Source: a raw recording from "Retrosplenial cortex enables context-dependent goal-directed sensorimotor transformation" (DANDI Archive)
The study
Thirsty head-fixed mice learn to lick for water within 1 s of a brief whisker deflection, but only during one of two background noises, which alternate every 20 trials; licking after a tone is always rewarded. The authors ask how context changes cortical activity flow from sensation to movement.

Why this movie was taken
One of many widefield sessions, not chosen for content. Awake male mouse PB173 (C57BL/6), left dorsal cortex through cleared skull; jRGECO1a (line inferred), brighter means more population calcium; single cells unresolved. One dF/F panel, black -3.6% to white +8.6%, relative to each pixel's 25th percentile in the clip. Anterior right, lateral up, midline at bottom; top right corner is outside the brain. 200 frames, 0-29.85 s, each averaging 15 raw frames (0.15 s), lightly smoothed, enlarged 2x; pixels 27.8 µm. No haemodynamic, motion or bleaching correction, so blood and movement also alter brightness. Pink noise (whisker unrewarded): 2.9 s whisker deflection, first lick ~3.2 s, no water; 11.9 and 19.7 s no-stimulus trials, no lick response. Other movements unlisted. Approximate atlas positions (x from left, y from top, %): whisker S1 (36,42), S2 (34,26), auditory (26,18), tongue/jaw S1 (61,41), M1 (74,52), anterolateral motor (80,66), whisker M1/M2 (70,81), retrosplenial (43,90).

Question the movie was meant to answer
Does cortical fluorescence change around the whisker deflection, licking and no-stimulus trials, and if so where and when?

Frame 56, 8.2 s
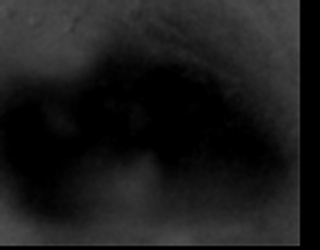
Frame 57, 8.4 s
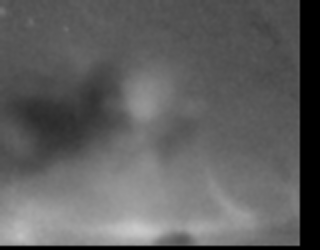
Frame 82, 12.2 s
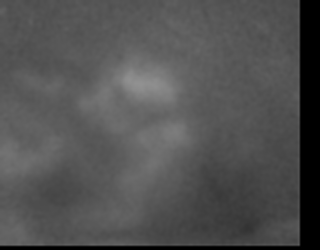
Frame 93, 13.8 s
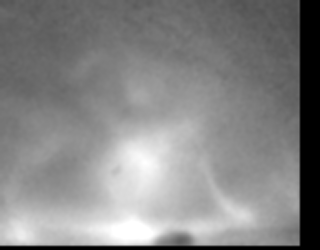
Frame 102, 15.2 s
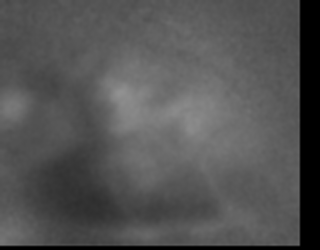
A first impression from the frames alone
Paired cortical silences may be undersampled cycles of a fast rhythm centred on perioral cortex. Seen: lows come in pairs about 0.3 to 0.6 s apart (7.7/8.2, 22.1/22.4, 28.8/29.4 s), with changes near full scale between successive frames. The later, deeper lows all include face S1, and at 22.4, 28.9 and 29.4 s the deepest part lies there. Known: these frames sample at 6.7 Hz, so a rhythm near 5 Hz would be attenuated and could appear as a cycle of about 0.6 s. In rodent absence-epilepsy models, spike-wave discharges often start in perioral S1; awake mice also show benign oscillations of about 5 Hz. Inference: the apparent down states could be brief oscillatory bursts, normal or spike-wave-like, rather than single pauses. This is not a diagnosis; the drop also outruns typical jRGECO1a clearance, so some non-calcium contribution remains possible.

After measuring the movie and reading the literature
Possible fast rhythm behind, not in, face cortex
In one of three sudden dimming episodes in this mouse's cortex, the signal at the back of the hemisphere flickered about three times a second while the face area mostly stayed dim, but chance is not excluded and nothing measured points to an epileptic discharge.

The rhythm cannot be proved from this movie. Each frame averages 15 raw frames, nothing above 3.3 Hz is resolved, deep values are clipped, and no pupil, video or LFP is available. Averaging and sampling could themselves turn a 10 Hz signal, or irregular pauses, into apparent alternation. Against phase surrogates the alternating run gives p=0.058 here and 0.022 in PB175 at one threshold, but 0.25 and 0.68 at another.

The dark flashes are real. At 8.25, 22.35 and 29.4 s between 68 and 83% of the measured brain falls more than 2% below reference, each with a smaller low 0.3-0.6 s earlier. Cortex changes by up to 8% between frames while the corner outside the brain moves by 0.3% or less. Pairing is not special: three close pairs among nine minima, 1.55 expected, p=0.18.

The reader's idea of a hidden fast rhythm fits one of the three lows, in a different place. From 21.75 to 23.25 s visual cortex swings on every frame for ten steps; a medial block follows for seven and whisker S1 joins in part. Face S1 stays below -2% for six frames, with one partial rebound. Jitter in the low windows rises four to five fold posteriorly and less than two fold in face S1, which is about the rise seen across the rest of the field. In all three pairs the first low is deepest posteriorly. The other two lows swing irregularly.

Strict alternation fits about 3.1-3.55 Hz or a strongly attenuated 10 Hz, not 5 Hz. It appears in two of five calcium movies: PB173 and PB175, once each. It is absent from PB173's other session, PB189, PB190 and the one tdTomato control. PB189 has lows of up to ten frames without it. In PB175 a dark bar also changes contrast over these frames, so movement may contribute.

The fast fall need not be non-calcium: half-decay in the cited Thy1 line is 150 ms.

Best reading, inferred: local low-calcium episodes of quiet wakefulness, with at most an occasional burst of the normal posterior 3-6 Hz rhythm known from V1 LFP, widefield calcium and, nearest, linked V1-retrosplenial voltage bouts near 5 Hz. Irregular pauses remain a strong rival. The spike-wave reading has little support but a 5-9 Hz rhythm would be largely averaged away, so it is not excluded. The paper passages found do not discuss this. The existing 100 Hz data with the authors' pupil and face video would decide.

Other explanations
1) Irregular single pauses (ordinary slow fluctuations or down states), runs and pairs by chance: about 35%. For: pairing p=0.18; run test not robust; no strict alternation in 2 of 3 lows; PB189 shows sustained lows of up to 10 frames without it. Against: 10 large alternations over one contiguous region, similar region in PB175.
2) Spike-wave-like discharge from perioral S1: about 3%. For: face S1 is low in later frames; V1 calcium is suppressed in stargazer seizures; averaging passes only 0.30 at 5 Hz, 0.16 at 8 Hz and none at 6.67 Hz, and clipping hides face detail, so this movie cannot exclude it. Against: visible alternation is posterior; perioral focus is a WAG/Rij rat result with 7-10 Hz trains of at least 1 s; C57BL/6J controls in one EEG study were 'virtually SWD-free'.
3) Blood volume, heartbeat, breathing or motion as main cause: about 11%. For: no correction; midline spot and top-left specks change contrast; breathing rate was not recorded and could lie near 3 Hz; heart near 10 Hz could alias to the same alternation; in PB175 the dark bar across posterior cortex changes width and edge contrast across these frames. Against: corner moves by 0.3% or less, amplitude follows cortical regions, and in 1 of 1 tdTomato movie no sampled cortical ROI stepped down more than 1.13% and the longest run was 2. That movie's one large step (-6.0%) is at the frame's anterior edge.
4) Splice or display error: about 1%.

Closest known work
Nearest: PMC12894671 (opened, passages): awake-mouse widefield voltage imaging; spontaneous and evoked 5-Hz bouts in V1 with co-occurring ones in retrosplenial cortex (median spontaneous bout 480 ms after drug injection). Same: areas, brevity, neighbouring frequency. Differs: voltage not calcium, about 5 not 3.3 Hz, visual stimulation and psychedelics.
PMC7758730 (opened, passages): widefield GCaMP in task mice, 3-6 Hz power higher before misses, strongest effect in somatomotor cortex, mostly spiking in origin by muscimol. Differs: averaged power and global, not single bursts inside lows.
PMC6367010 (opened, passages): prominent 3-6 Hz LFP in waking immobile mouse V1, with 'spike' and 'wave' shape but treated as normal and alpha-like.
PMC6331430 (opened, passages): review of local activation and deactivation in quiet wakefulness.
PMC4532477 (opened, passages): perioral onset of spike-wave discharges in WAG/Rij rats; topography does not match.
PMC5955878 (opened, passages): suppressed V1 calcium in stargazer seizures; disease model.
PMC12855067 (opened, passages): C57BL/6J controls virtually free of spike-wave discharges.
PMC6181368 (opened, passages): Thy1-jRGECO1a half-decay 110-180 ms.
Left as new, if real: the posterior burst coinciding with a low in face S1, in calcium, once each in two mice.

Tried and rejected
Pairing against phase-randomised surrogates: p=0.18, rejected as a rule. Same waveform everywhere: rejected, corner nearly flat, although the top-left edge follows weakly. Perioral focus of the visible fast component: rejected, posterior maximum, with clipped face pixels as a limit. 'Drop outruns indicator': not upheld given the 150 ms half-decay. 5 Hz as source of the strict alternation: rejected by the alias calculation; it remains possible for the 4-frame spacings, each one interval. Generality: alternation in PB175 only among 4 other calcium movies. Not possible here: raw frames, spectra above 3.3 Hz, pupil, video, LFP.

